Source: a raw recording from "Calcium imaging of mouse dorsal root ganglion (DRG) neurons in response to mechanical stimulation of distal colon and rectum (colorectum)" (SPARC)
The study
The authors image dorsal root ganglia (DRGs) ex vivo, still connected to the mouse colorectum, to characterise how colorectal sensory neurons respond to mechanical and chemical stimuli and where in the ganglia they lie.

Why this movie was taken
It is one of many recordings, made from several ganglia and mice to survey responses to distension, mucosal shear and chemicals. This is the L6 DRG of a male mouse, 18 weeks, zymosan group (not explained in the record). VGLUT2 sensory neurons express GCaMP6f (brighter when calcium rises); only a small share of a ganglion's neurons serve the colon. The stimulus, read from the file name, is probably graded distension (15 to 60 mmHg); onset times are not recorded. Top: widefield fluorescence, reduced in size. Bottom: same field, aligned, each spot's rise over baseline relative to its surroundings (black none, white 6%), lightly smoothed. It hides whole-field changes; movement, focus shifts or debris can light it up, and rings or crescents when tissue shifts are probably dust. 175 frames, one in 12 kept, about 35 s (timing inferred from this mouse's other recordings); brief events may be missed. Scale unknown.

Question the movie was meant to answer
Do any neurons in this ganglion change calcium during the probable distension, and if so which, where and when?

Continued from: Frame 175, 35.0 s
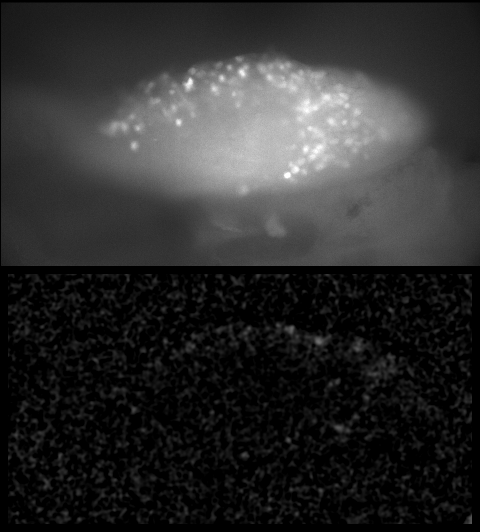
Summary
This L6 ganglion holds sensory somata whose axons reach the gut wall. Spikes invading a soma open voltage-gated calcium channels and brighten GCaMP6f; pumps and mitochondria then clear the calcium.

A handful of neurons fired among a silent majority. Before 11 s the ganglion held still, yet a lower dense-group neuron was active at 0.0 s, the strong neuron flickered near 1.4 s and a separate lower-tip neuron burst near 5.7 s. Then the ganglion was displaced four times, at about 11.1–16.1, 17.6–22.6, 24.1–29.1 and from 30.7 s to the end. The strong neuron rose with each displacement and fell silent or nearly so after each return seen, but its responses shrank after the first. An upper-side neuron followed the first two, the lower dense-group neuron only the last two, and a cell nearer the outer end responded most to the fourth. The lower-tip neuron peaked near 5.7, 15.5, 19.5, 21.7 and 28.8 s. Upper-edge patches and the broad outer patch are probably movement or drift.

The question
Largely yes, by inference. Periods of 5 s with gaps of about 1.5 s match stepped distension: related work used four 5 s steps of 15, 30, 45 and 60 mmHg (PMC6513768). This mouse's second distension recording of the same layer shows four such displacements too, whereas its shear-flow recording shows one long one. The movements therefore probably mark the steps, although pressure itself is unrecorded.

The strong neuron (12.9, 18.9, 24.7 and 31.4 s) is the best candidate distension-driven afferent. The upper-side neuron (16.1, 19.9 s) and the outer-end cell (14.5, 31.4 s) are probable. The lower dense-group neuron (25.8, 31.2 s) could be a higher-threshold afferent if pressure rose step by step, but it also fired at the start. All lie in or at the edge of the dense group; the opposite margin group shows no convincing transient. Movement alone is a poor explanation: the same site showed no such signal during similar shifts in the second distension recording.

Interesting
First, the lower-tip neuron bursts at irregular intervals of about 2 to 10 s, once before any displacement and never at a fixed delay after one; it does so in this mouse's other recordings too. I am confident of the repetition and fairly confident that it is not step-driven. Intrinsic bursting or sensitised endings could cause it. Recording without distension, then cutting the nerve, would separate them; bursts surviving the cut would arise in or near the ganglion.

Second, the strong neuron's response weakens from about 15% to 12% and then 6%, recovering only to 8%, although pressure probably rises. It was active during the long shear-flow displacement, yet silent in the second distension recording. It might be a muscular-mucosal afferent that fatigues, but the class is uncertain. Timestamped repeats with longer rests would test fatigue.

Third, different cells dominate early and late steps. This might reflect low and high thresholds, or sensitisation. Confidence is low with one sequence here. Randomising the step order, with colon retrograde tracing, would test it.

